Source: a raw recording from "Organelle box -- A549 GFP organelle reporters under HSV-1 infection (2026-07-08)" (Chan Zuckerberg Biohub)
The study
Live human A549 lung adenocarcinoma cells, each well carrying one GFP-tagged organelle marker, were left uninfected or given mCherry-tagged herpes simplex virus 1 (HSV-1) at MOI 3. The collection lets organelles, cell form and nuclei be compared with and without virus.

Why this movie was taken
It is one of 32 infected fields (wells B4, C4) with the peroxisome marker PEX3; 18 uninfected fields (A4, D4) are the controls. It was not chosen for its content and may be uneventful. Top left: GFP-PEX3, maximum projection that may miss part of the cell depth. Top right: label-free phase, one plane. Bottom left: virus mCherry, which fills infected cells, one plane. Bottom right: Hoechst (DNA), one plane. Spinning-disk confocal, 0.351 µm per pixel. Seven frames, at 0, 3, 6, 9, 12, 15 and 18 h after virus was added; cells can move, divide or detach unseen between frames. Fluorescence is shown at gamma 0.7 with fixed contrast, and the brightest parts can saturate. There is no correction for bleaching, drift or focus. Fields of one well may overlap and are not independent replicates.

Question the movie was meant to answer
Do the viral mCherry signal, peroxisomes, cell shape and nuclei change over 18 h after virus addition, and if so when and in which cells?

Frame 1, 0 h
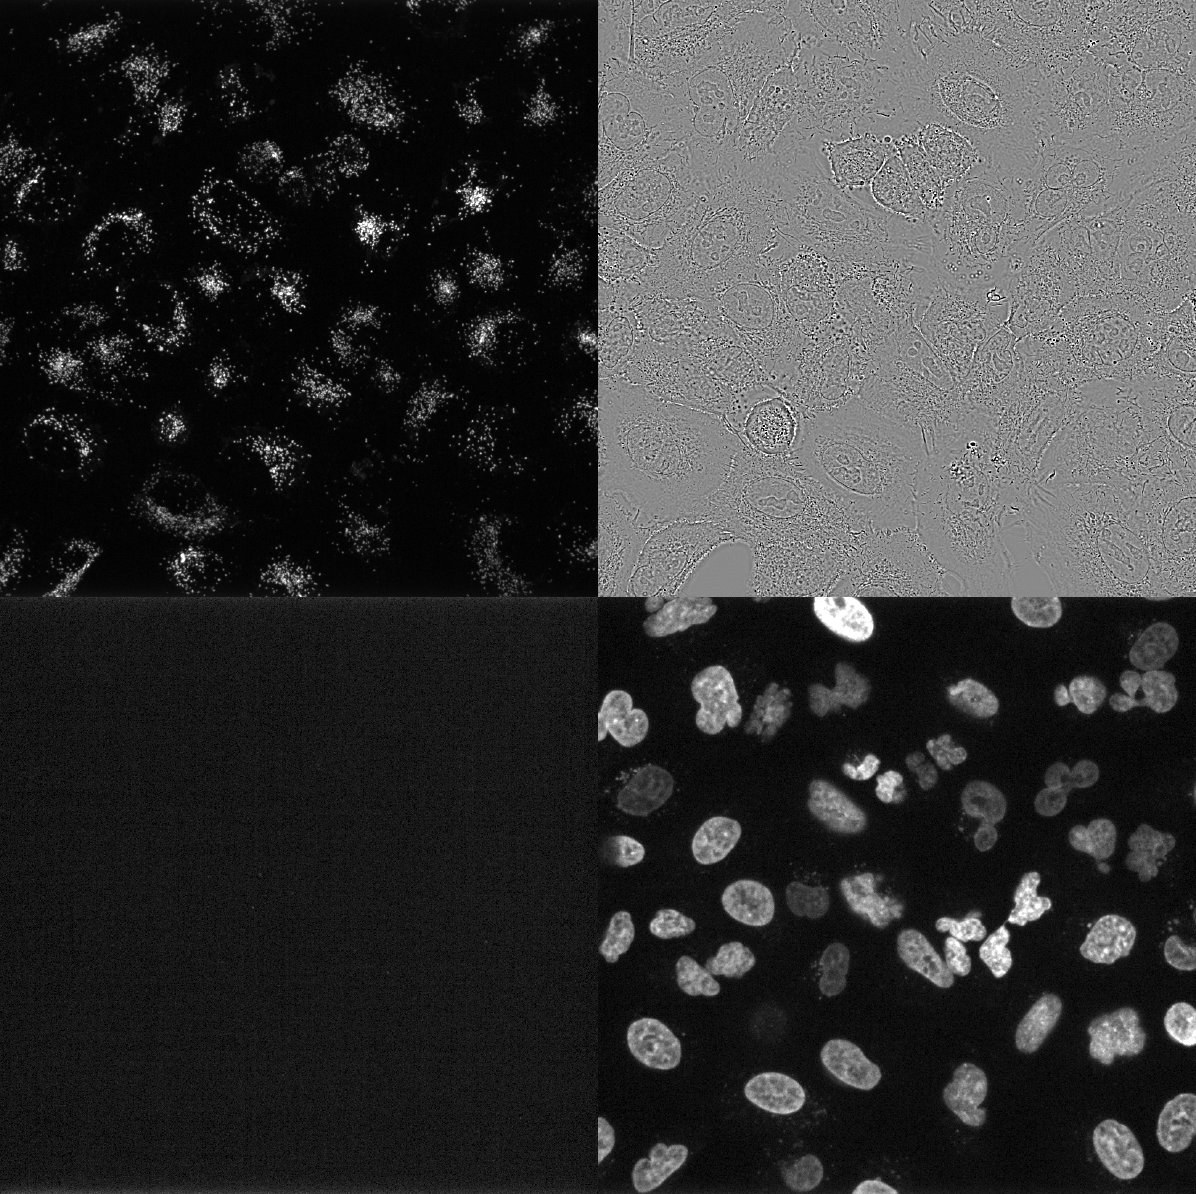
These are living A549 lung carcinoma cells in a nearly confluent sheet, at the moment HSV-1 is added. PEX3 sits in the peroxisome membrane, where it helps insert other membrane proteins, so each GFP-PEX3 dot is one peroxisome or a tight cluster. Peroxisomes oxidise fatty acids, handle peroxide, make plasmalogen precursors and carry some of the antiviral adaptor MAVS. In other cells, HSV-1 capsids travel along microtubules to nuclear pores and release DNA into the nucleus, where viral genes are expressed and genomes replicated; peroxisome numbers have been reported to rise during infection (PMC9366835). The movie tests whether such changes follow viral mCherry here.

At this point no cell shows mCherry above background, as expected before the viral genome has been expressed; this cannot show which cells have bound virus. Peroxisomes are discrete, gathered beside the nucleus in many cells and ringing it in others, probably reflecting their microtubule-based arrangement. Most cells are flat and spread, with nucleoli visible in phase, but a small raised group and one rounded cell already stand out. Many nuclei are smooth ovals, yet many others are lobed or fragmented-looking, and two are joined by a short, thin neck of DNA, probably a chromatin bridge left by faulty division. Because all this precedes viral expression, nuclear lobing or bridging alone cannot later be read as infection.

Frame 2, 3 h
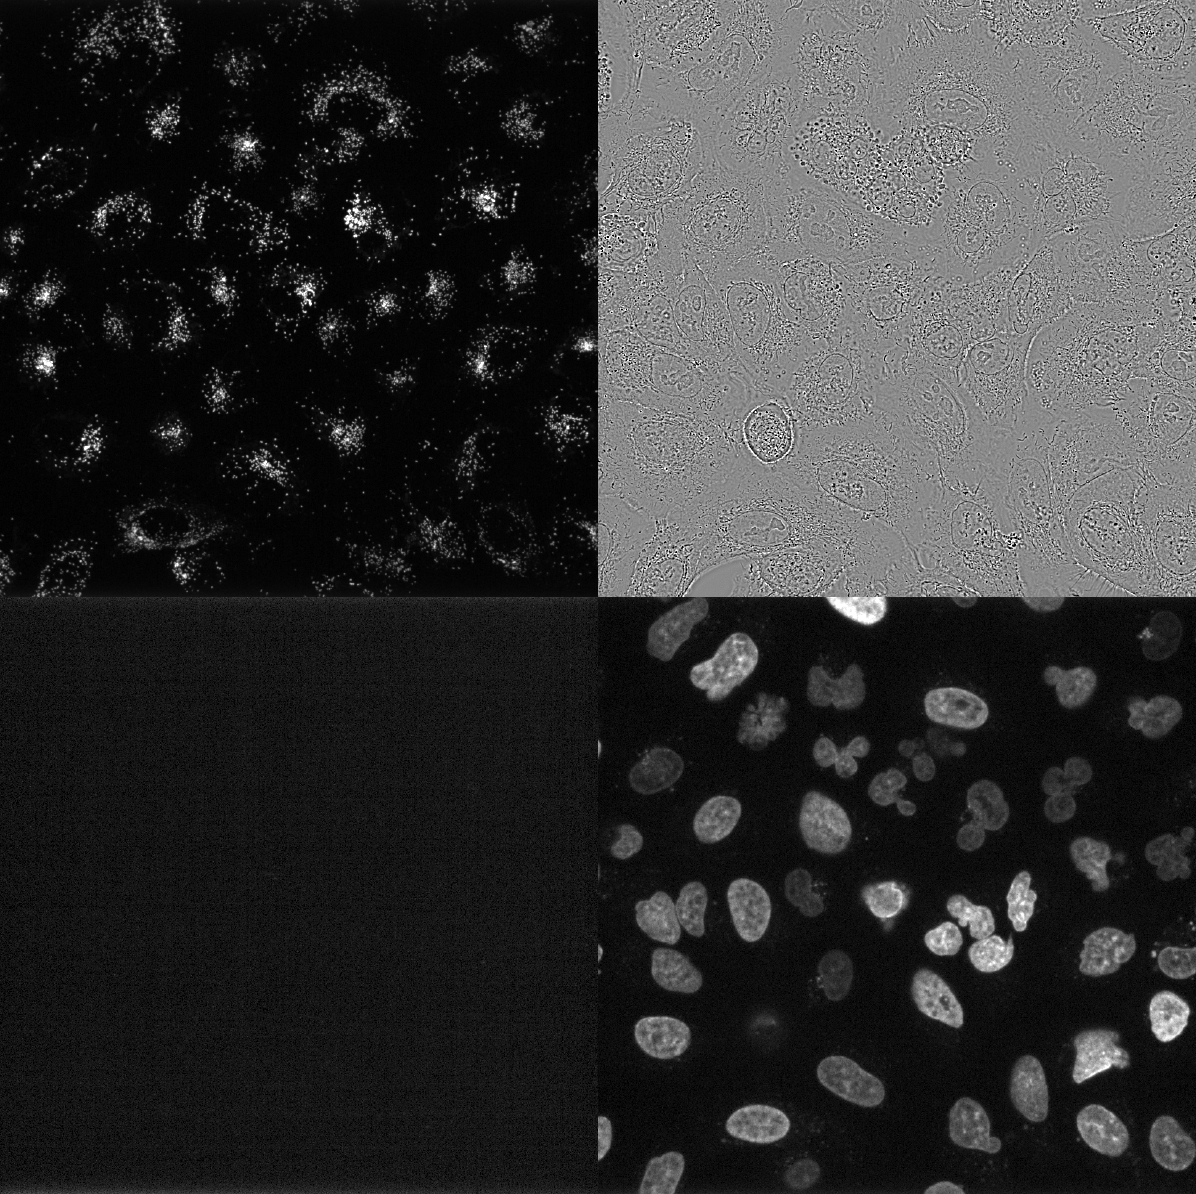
The cells are still in the period before detectable reporter expression: no cell shows mCherry above background. Elsewhere, HSV-1 immediate-early transcription starts within the first hours, so viral genes may already be active in some nuclei, but a fluorescent protein must also be made, mature and accumulate. A dark cell cannot be called uninfected.

Peroxisomes remain separate puncta in juxtanuclear clusters or rings, with no consistent change in abundance or arrangement, so the shifts seen mostly follow cell movement. Several nuclei change outline in both directions; one two-lobed nucleus now looks oval, suggesting that lobing is partly a matter of deformation or orientation.

The clearest change is in the raised group, whose smooth, sharp borders have given way to a coarsely granular surface above dimmer, multilobed nuclei. This is probably stress or early degeneration, and since the group already stood out at 0 h, virus need not be the cause. The rounded cell persists, its DNA barely visible in this plane, so mitosis cannot be judged.

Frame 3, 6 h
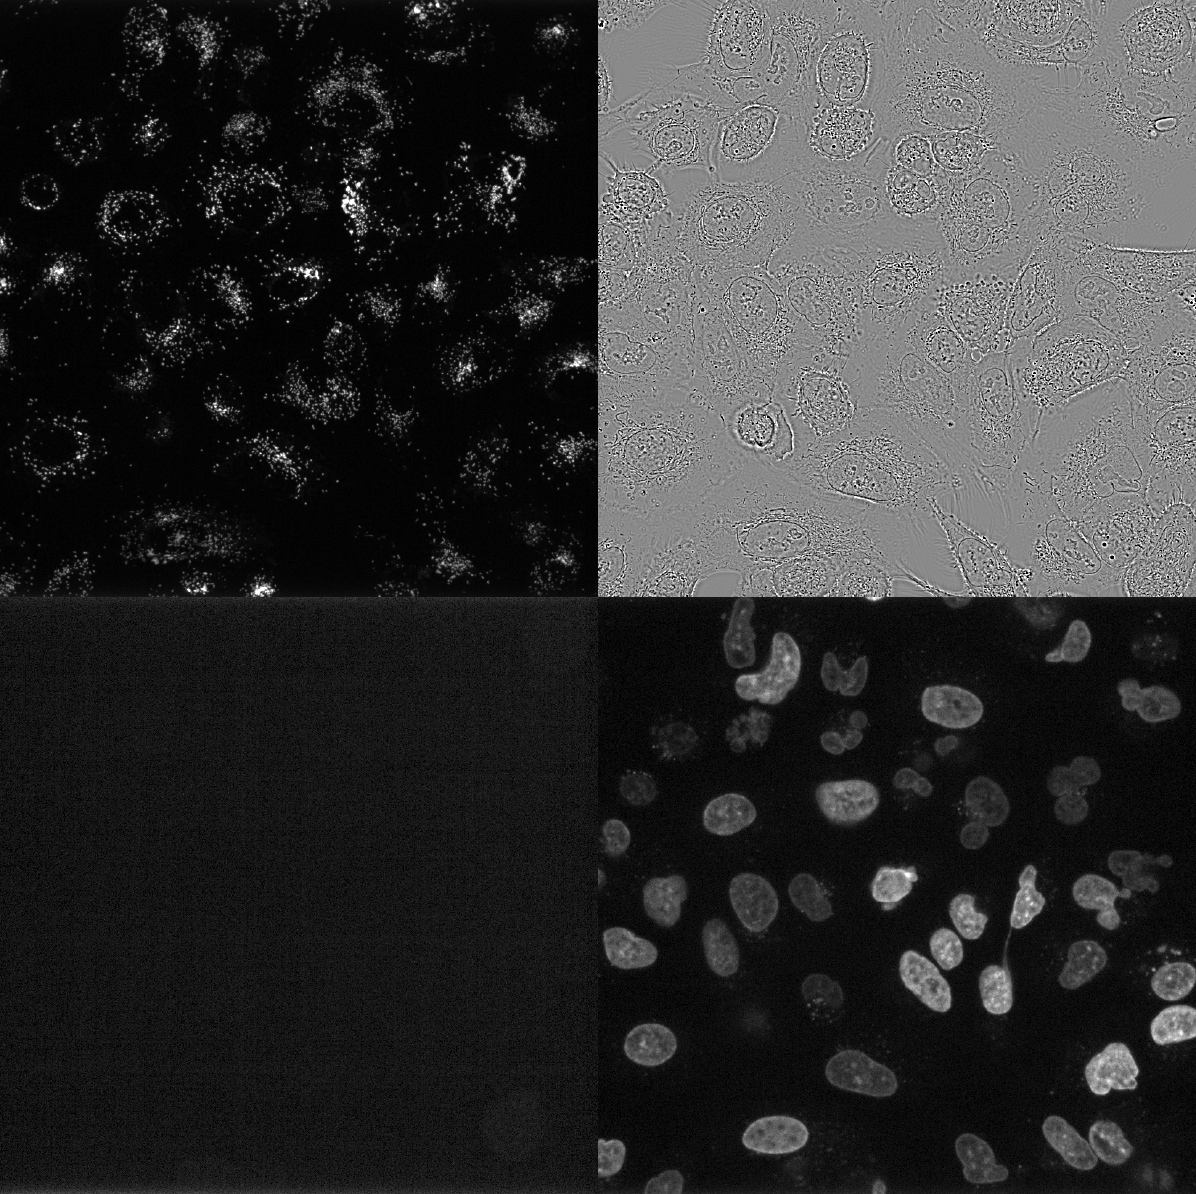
The sheet is losing its spread form: several cells have contracted into compact bodies with sharp borders, and gaps with thin retraction fibres have opened between neighbours, over roughly 5% of the field. Uninfected fields instead close their gaps over these hours, so this retraction probably belongs to the virus-treated state, although it is still small. mCherry is only hinted at, as a very faint haze over at least two cells, one near the lower-right corner and one at the upper-right edge, so shape change largely precedes detectable reporter.

Peroxisomes remain separate puncta, but several dense juxtanuclear clusters have loosened or become perinuclear rings. This is probably redistribution during contraction or microtubule rearrangement; no consistent rise in number is evident. The raised group has separated into a few small rounded cells that keep lobed nuclei and PEX3 puncta, so they have rounded up rather than plainly disintegrated. The cell that was round from the start has lost most of its PEX3 signal and is probably dying.

Two nuclei have moved apart with a thin DNA strand about 15 µm long stretched between them. They were already joined by a short neck at 0 h, so this is probably a chromatin bridge from faulty division, not a viral effect.

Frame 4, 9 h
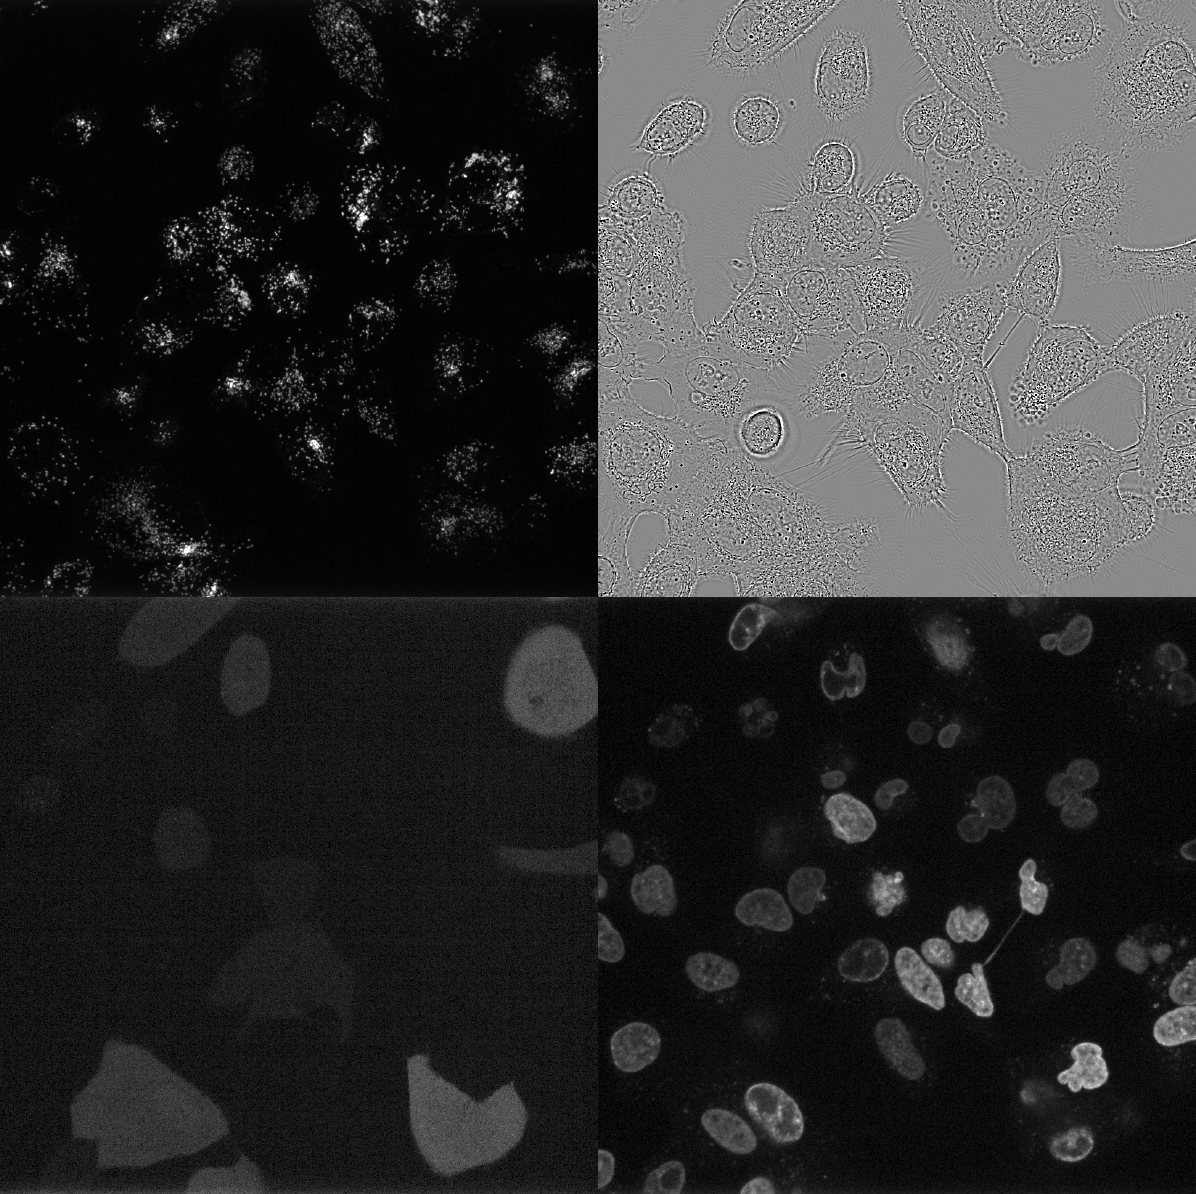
Viral expression has now become detectable, and very unevenly: several cells are filled with mCherry, a few are faint, and many neighbours remain dark. Both hazy cells of 6 h are now among the brightest, so that haze was real signal. The spread may reflect different viral doses or timing; in other cells, onset at one dose varied by more than 3 h (PMC5671993).

Nuclei in several positive cells have changed too. DNA now outlines their rim and a few clumps around a dim interior, most clearly in a U-shaped nucleus that was already lobed, and in a faintly positive cell. In other cells, HSV-1 replication compartments grow over about 6–11 h and push host chromatin to the nuclear edge (PMC6832731), which probably explains this; unlike lobing, it tracks the reporter.

The sheet's main retraction happens in this interval: cell-free area jumps from about 5% to 20% of the field, while uninfected fields stay closed or keep closing. Dark cells retract too, so contraction does not mark only mCherry-positive cells, though dark cells may be infected. Peroxisomes remain punctate, and two of the strongest PEX3 clusters lie in mCherry-dark cells, but the field's total PEX3 signal has fallen to about 60% of its starting level, a loss uninfected fields do not show. The chromatin bridge persists, straighter and about 23 µm long.

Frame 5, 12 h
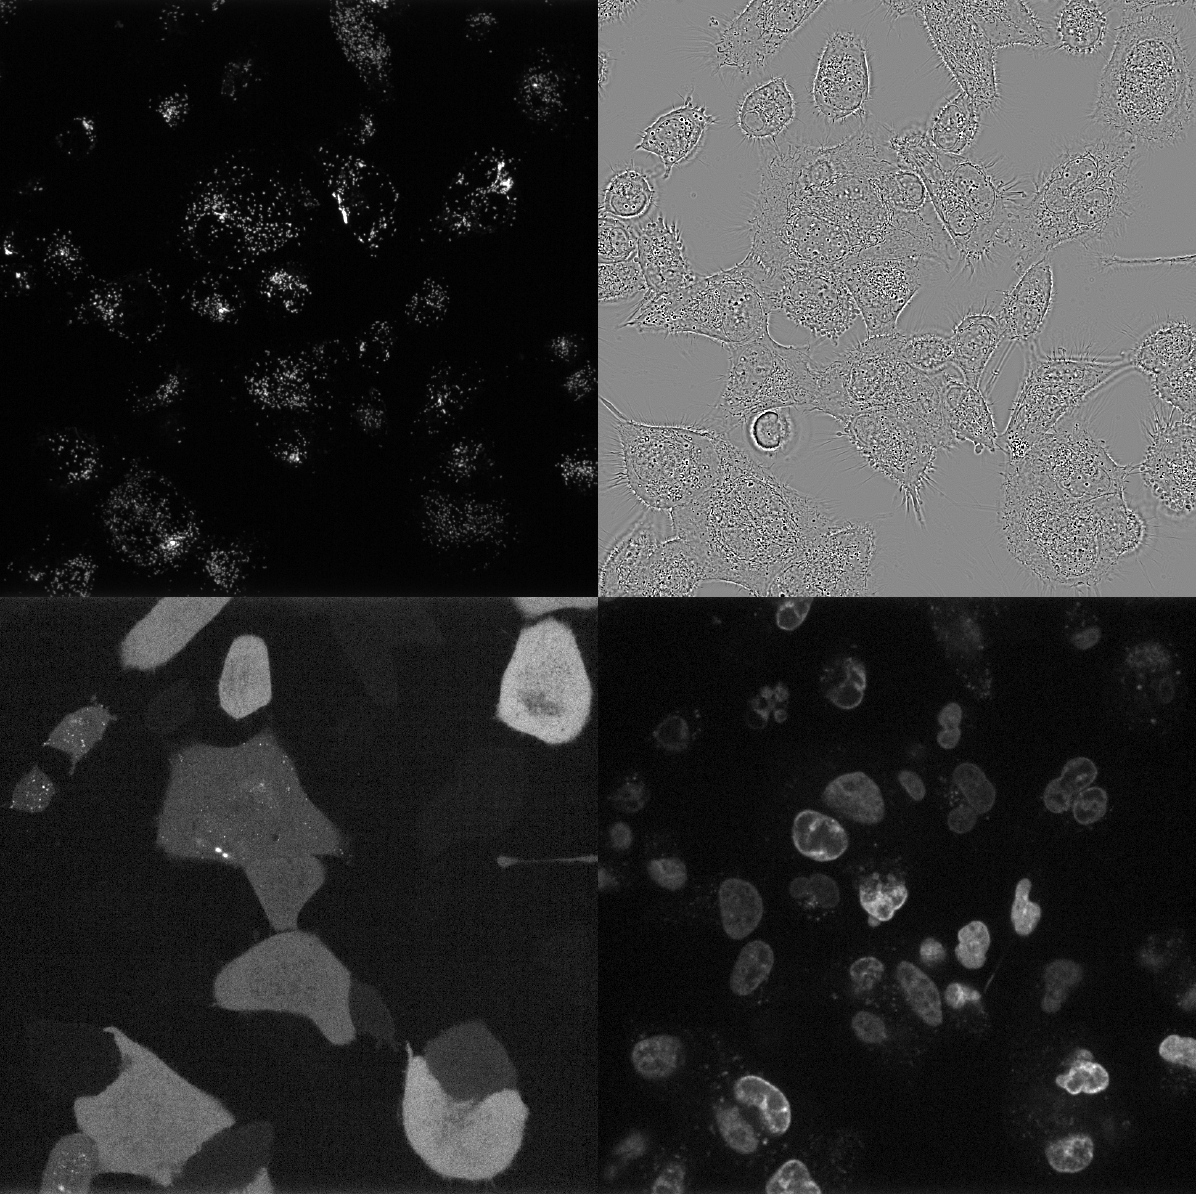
Viral gene expression is now spreading through the sheet and rising in cells already lit: the mCherry-positive cells of 9 h are much brighter, and many dark or barely positive neighbours have joined them. Different doses or delayed starts could explain this; at 12 h, secondary infection is possible but unproven.

The faint cell in the upper centre has been replaced by a broad, evenly filled territory with at least two large nuclei and peroxisomes scattered across it. It covers a neighbour that was fully mCherry-dark at 9 h and now shares the same level with no internal step. Fusion is plausible, since HSV-1 glycoproteins can fuse cells, but unseen spreading or overlap could look similar. Elsewhere, sharp mCherry steps show neighbours remaining separate. Bright mCherry dots appear in a few cells; in the territory some lie over the nuclei, in small compact cells others are cytoplasmic, so they need not be one structure.

Rim-and-clump chromatin now appears in more nuclei, including a three-lobed group in a barely positive cell, so it can precede strong reporter. The most compact PEX3 clusters, some streak-like, lie in dark or barely positive cells, whereas peroxisomes in the bright lower-right cell are fine and dispersed. Total PEX3 signal has fallen further, to about half its starting level, as it does not in uninfected fields. The chromatin bridge is only partly visible, broken or out of plane.

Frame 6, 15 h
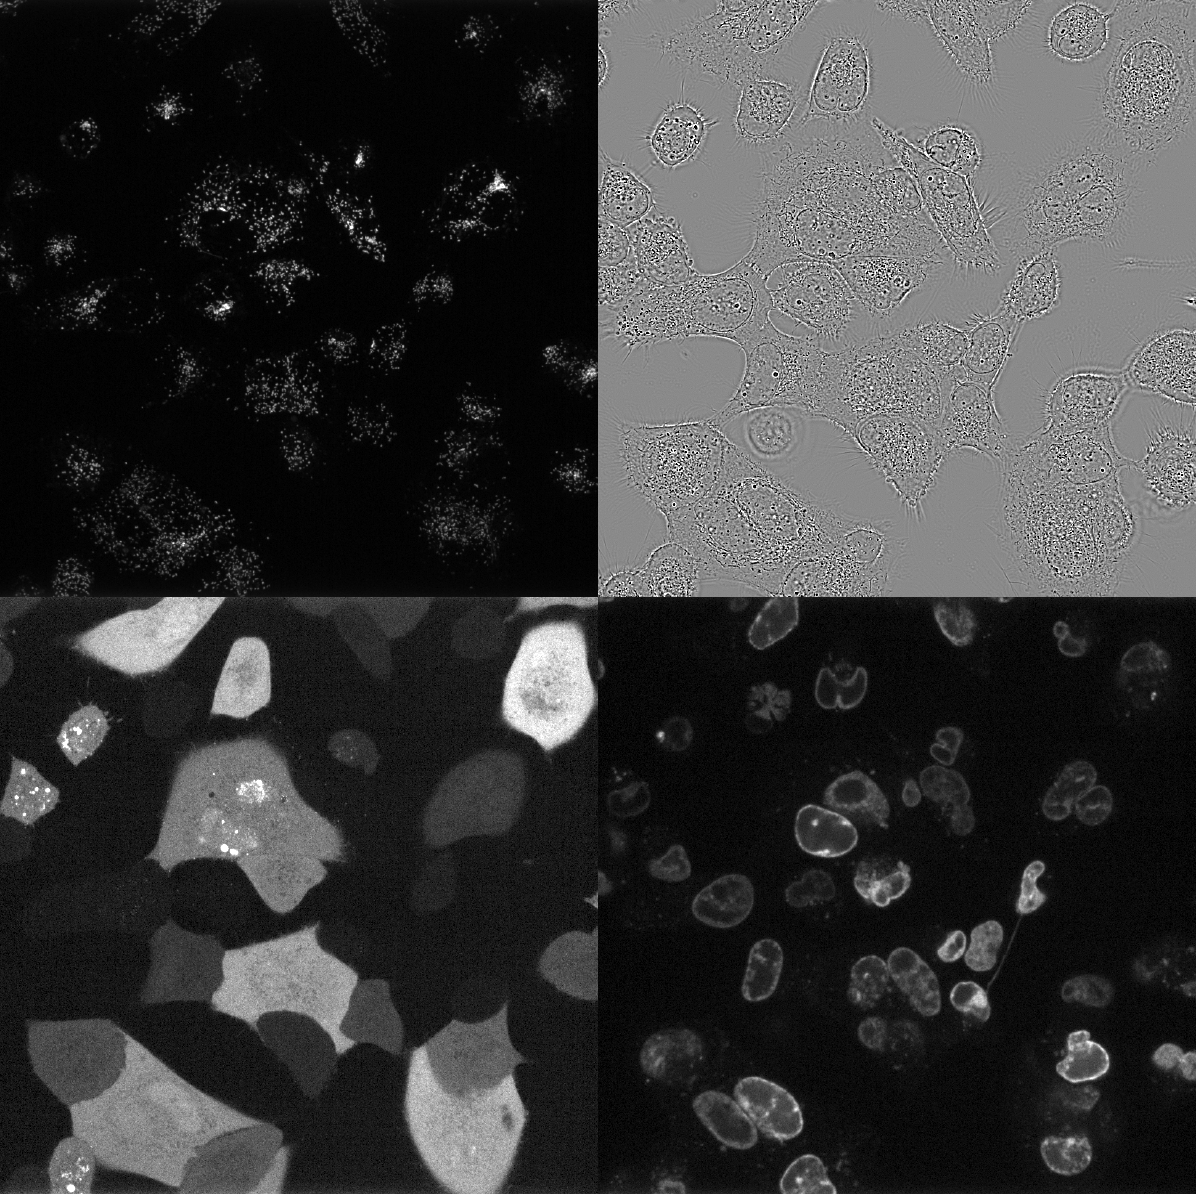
Infection is now advancing across most of the sheet: cells already expressing mCherry brighten further, while many cells dark or barely positive at 12 h cross detection, including the large spread cell at right and several around the bright central cell. Most new positives are dim, so expression is staggered; secondary spread is possible but unproven. Sharp reporter steps still separate most neighbours, so cell-cell fusion is not widespread.

Rim-and-clump chromatin around a dim interior has become common, including in dim cells, consistent with expanding replication compartments. Of the bridged nuclei, one shows it clearly and the other faintly, and their strand is again continuous, so at 12 h it was probably out of plane, not broken.

In the broad territory, mCherry dots have grown into bright patches that lie within the outlines of its two large nuclei. In one, the patch fills the DNA-poor interior, just where a replication compartment would displace chromatin, so viral protein or retained reporter gathering there is more likely than lysosomes. Small compact cells also carry bright dots in the cytoplasm, of unknown identity.

Peroxisomes lose the 12 h streaks in one cell and a tight cluster in the bright lower-left cell, but compact clusters persist elsewhere, with no rise in number. The cell round from the start has faded to a ghost without PEX3 or mCherry, so it probably died. Some cells have re-spread, yet cell-free area stays near a quarter of the field, so contraction has levelled off rather than reversed.

